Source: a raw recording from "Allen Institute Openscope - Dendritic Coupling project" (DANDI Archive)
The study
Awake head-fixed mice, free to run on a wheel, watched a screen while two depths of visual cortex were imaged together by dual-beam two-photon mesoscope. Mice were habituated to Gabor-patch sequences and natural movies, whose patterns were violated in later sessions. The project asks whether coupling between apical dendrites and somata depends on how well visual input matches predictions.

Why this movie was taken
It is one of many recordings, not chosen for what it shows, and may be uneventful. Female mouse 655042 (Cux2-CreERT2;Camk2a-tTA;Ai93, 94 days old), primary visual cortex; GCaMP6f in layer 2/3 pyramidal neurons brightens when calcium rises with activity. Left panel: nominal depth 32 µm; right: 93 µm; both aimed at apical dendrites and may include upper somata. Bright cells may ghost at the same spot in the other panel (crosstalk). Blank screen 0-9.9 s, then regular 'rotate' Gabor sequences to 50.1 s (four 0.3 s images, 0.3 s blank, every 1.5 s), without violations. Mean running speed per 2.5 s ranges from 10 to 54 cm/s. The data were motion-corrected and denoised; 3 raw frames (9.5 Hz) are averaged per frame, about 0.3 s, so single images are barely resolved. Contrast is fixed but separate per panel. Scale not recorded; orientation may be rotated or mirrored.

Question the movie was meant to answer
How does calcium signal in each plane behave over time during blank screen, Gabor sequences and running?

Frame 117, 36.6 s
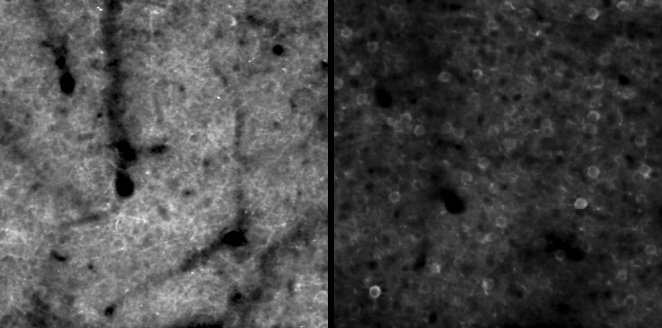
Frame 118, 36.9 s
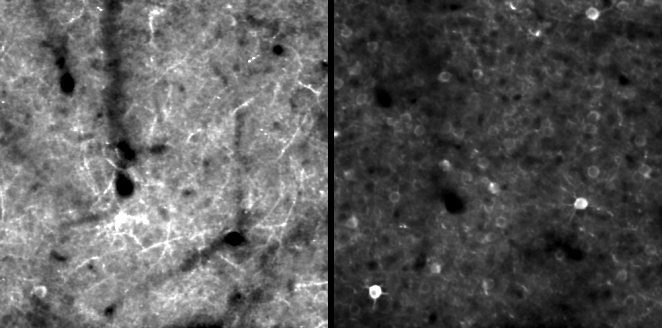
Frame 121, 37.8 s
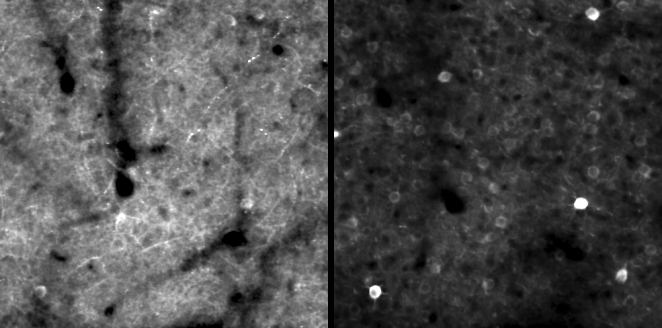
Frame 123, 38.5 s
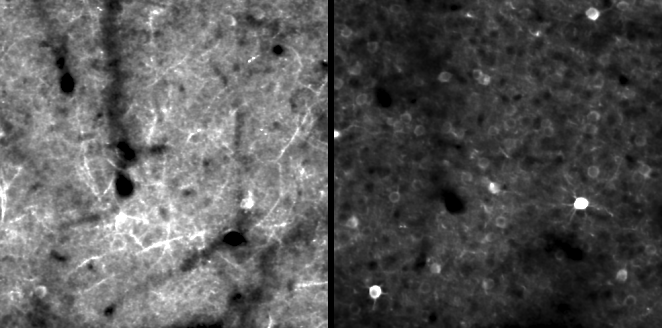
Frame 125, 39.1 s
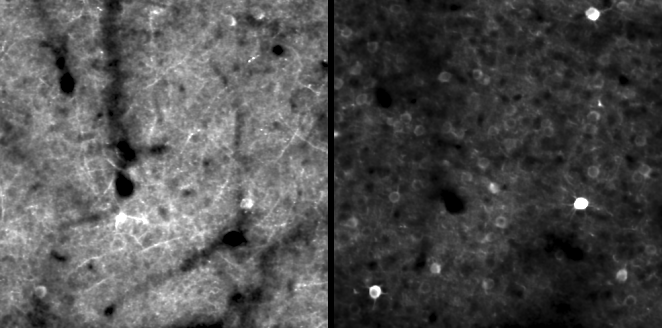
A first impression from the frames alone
Sequence-paced volleys switch on abruptly after about 18 ineffective sequences. Seen: apart from sparse single-cell events, no shared response follows sequence onsets from 9.9 to about 36 s. Then nine volleys run from 36.9 to 49.2 s at about 1.5 s spacing, each near a nominal onset. The background gives no stimulus change or violation at 36.9 s. Simple adaptation predicts the opposite order. Inference: a change in the orientations shown, a state-dependent gain change, or an internal rhythm entrained to the 1.5 s cadence.

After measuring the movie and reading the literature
Near-silent visual cortex abruptly answers repeating patterns
For 27 seconds a mouse's visual cortex barely responded to a repeating series of striped patterns, then from one repeat to the next its dendrites, background tissue and a minority of cell bodies (19 of 125) began brightening soon after each series started, for a reason the movie cannot reveal.

First, what could not be tested: the stimulus table, gaze, undenoised frames and a second 'rotate' block were not available. The cause of the switch is therefore open, and everything rests on one episode in one mouse.

What is seen is robust. The mouse watched Gabor sequences every 1.5 s from 9.9 s. Through 18 sequences the field barely responded: background-subtracted steps appeared in at most 1 of 125 cell bodies per sequence. A small locked signal of 0.4-0.7% was present, so the cortex was near-silent rather than silent. At sequence 19 the field mean rose 20-24% and 11 of 125 somata stepped up. All nine remaining sequences evoked a volley, with 4-8 somata in each and 19 of 125 in all. Most of the visible flash is dendrite and background, so this is not mass recruitment of cell bodies.

The volleys follow the display's timing: period 1.508 s (SE 0.013), peak 0.37 s after onset. The spatial pattern recurs and is unrelated to the average early pattern. Motion and duplicated frames are excluded; the rise scales with baseline, unlike uniform light leakage, although some diffuse light contributes. A slight depth change may accompany it.

Could processing have made it? Averaging three frames blurs latency and width. Denoising may share signal across time, which could create the faint precursor at sequences 17-18; one of two spontaneous events shows a similar ramp. Neither explains a fivefold-larger step than any seen earlier (0.177 versus 0.032). Bleed-through makes the planes one observation, not two. The clip is a 50 s excerpt: it cannot tell whether such switches are frequent.

The leading cause is an unlisted change within the 'rotate' block followed by adaptation (45%): the first volley is largest. Against it, the record mentions no change, and if orientation was redrawn each sequence, as in the predecessor, tuning cannot explain 18 near-silent repeats. A gate set by behaviour or gaze (30%) fits the slowing near 36 s, but a slower bout at 22.5-27.5 s produced nothing similar. Stimulus-triggered hyperexcitability (15%) remains possible in this genotype, weakened by sparse and temporally spread somatic participation. An internal rhythm was not tested.

None of five other movies shows a switch, but none is a 'rotate' block. The nearest work opened, PMC10192216, reports onset-locked responses to the same kind of sequence; only this episode's near-absence then appearance is left as new. Reading the stimulus table at 36.9 s would probably settle it.

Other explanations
1. State or gaze gate, about 30%. For: speed fell 43 to 22 to 16 cm/s around 35-40 s; before the switch active regions per 2.5 s correlate negatively with speed (rho -0.77, 14 serially dependent bins); weak precursor. Against: the slower bout at 22.5-27.5 s (12, 10 cm/s) recruited 0, 0, 1, 0 of 125 somata at its sequences; volleys persist at 34-38 cm/s. Gaze untested.
2. Stimulus-triggered hyperexcitable or epileptiform bursts, about 15%. For: field-mean change above 10%; strong background component; published events in Cux2;Camk2a-tTA;Ai93, 1 of 7 mice. Against: published events are described as brief and typically absent in visual cortex; only 4-11 of 125 somata join each volley; after background subtraction 71 single-soma rises spread over the sequence (30, 24, 11, 2, 4 per 0.3 s bin; vector strength 0.57) rather than one instant. Averaging to 0.3 s hides true width; no field potential.
3. Internal rhythm entrained to 1.5 s, about 5%. Period fits; no sequence omitted, so untested.
4. Focus, light leak, motion or processing artefact alone, about 5%. Checks speak against it as the whole explanation; a small focus change is not excluded.

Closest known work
Nearest: PMC10192216 (opened, passages), with PMC10860604 (opened, passages): same kind of 1.5 s Gabor sequences in V1 dendrites and somata, with onset-locked responses. Left as new: one episode in which that response is nearly absent for 18 sequences and then large for 9; cause unknown.
PMC12803279 (opened): V1 layer 2/3 context effects change within about 7-10 repeats, but there a deviant response fades.
PMC10849505 (opened): V1 layer 2/3 sequence responses become more stimulus-locked, over days.
PMC5604087 (opened): field-wide epileptiform events in Ai93 lines, Cux2 1/7; brief, not reported as locked to a display in the passages read.
PMC8397750 (abstract only): gain of V1 response episodes varies across weeks.

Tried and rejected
1. 'Nearly all cells fire in one window, no separate A/B/C/D groups' (49 of 55 ROIs peak within 0.15-0.45 s): withdrawn. Background contaminated those ROIs; subtracted single-soma rises spread over about 0.9 s. Frames of 0.3 s cannot assign cells to images, and odd/even latency agreement was absent (rho -0.05).
2. Hidden orientation classes among volleys: residual structure in left (p<0.001), not right (p=0.13); split-half agreement on one of two axes only (0.46-0.55 versus -0.05 to 0.24). Undecided.
3. 'No response before 36 s': weakened; a small locked response exists, borderline without detrending (p 0.03-0.06, peak at 1.4 s rather than 0.3 s). The same test detects the late volleys and the same mouse's fixed block.
4. Dark-vessel test for added light: weak, because those pixels sit at the display floor; replaced by regression on unclipped pixels.

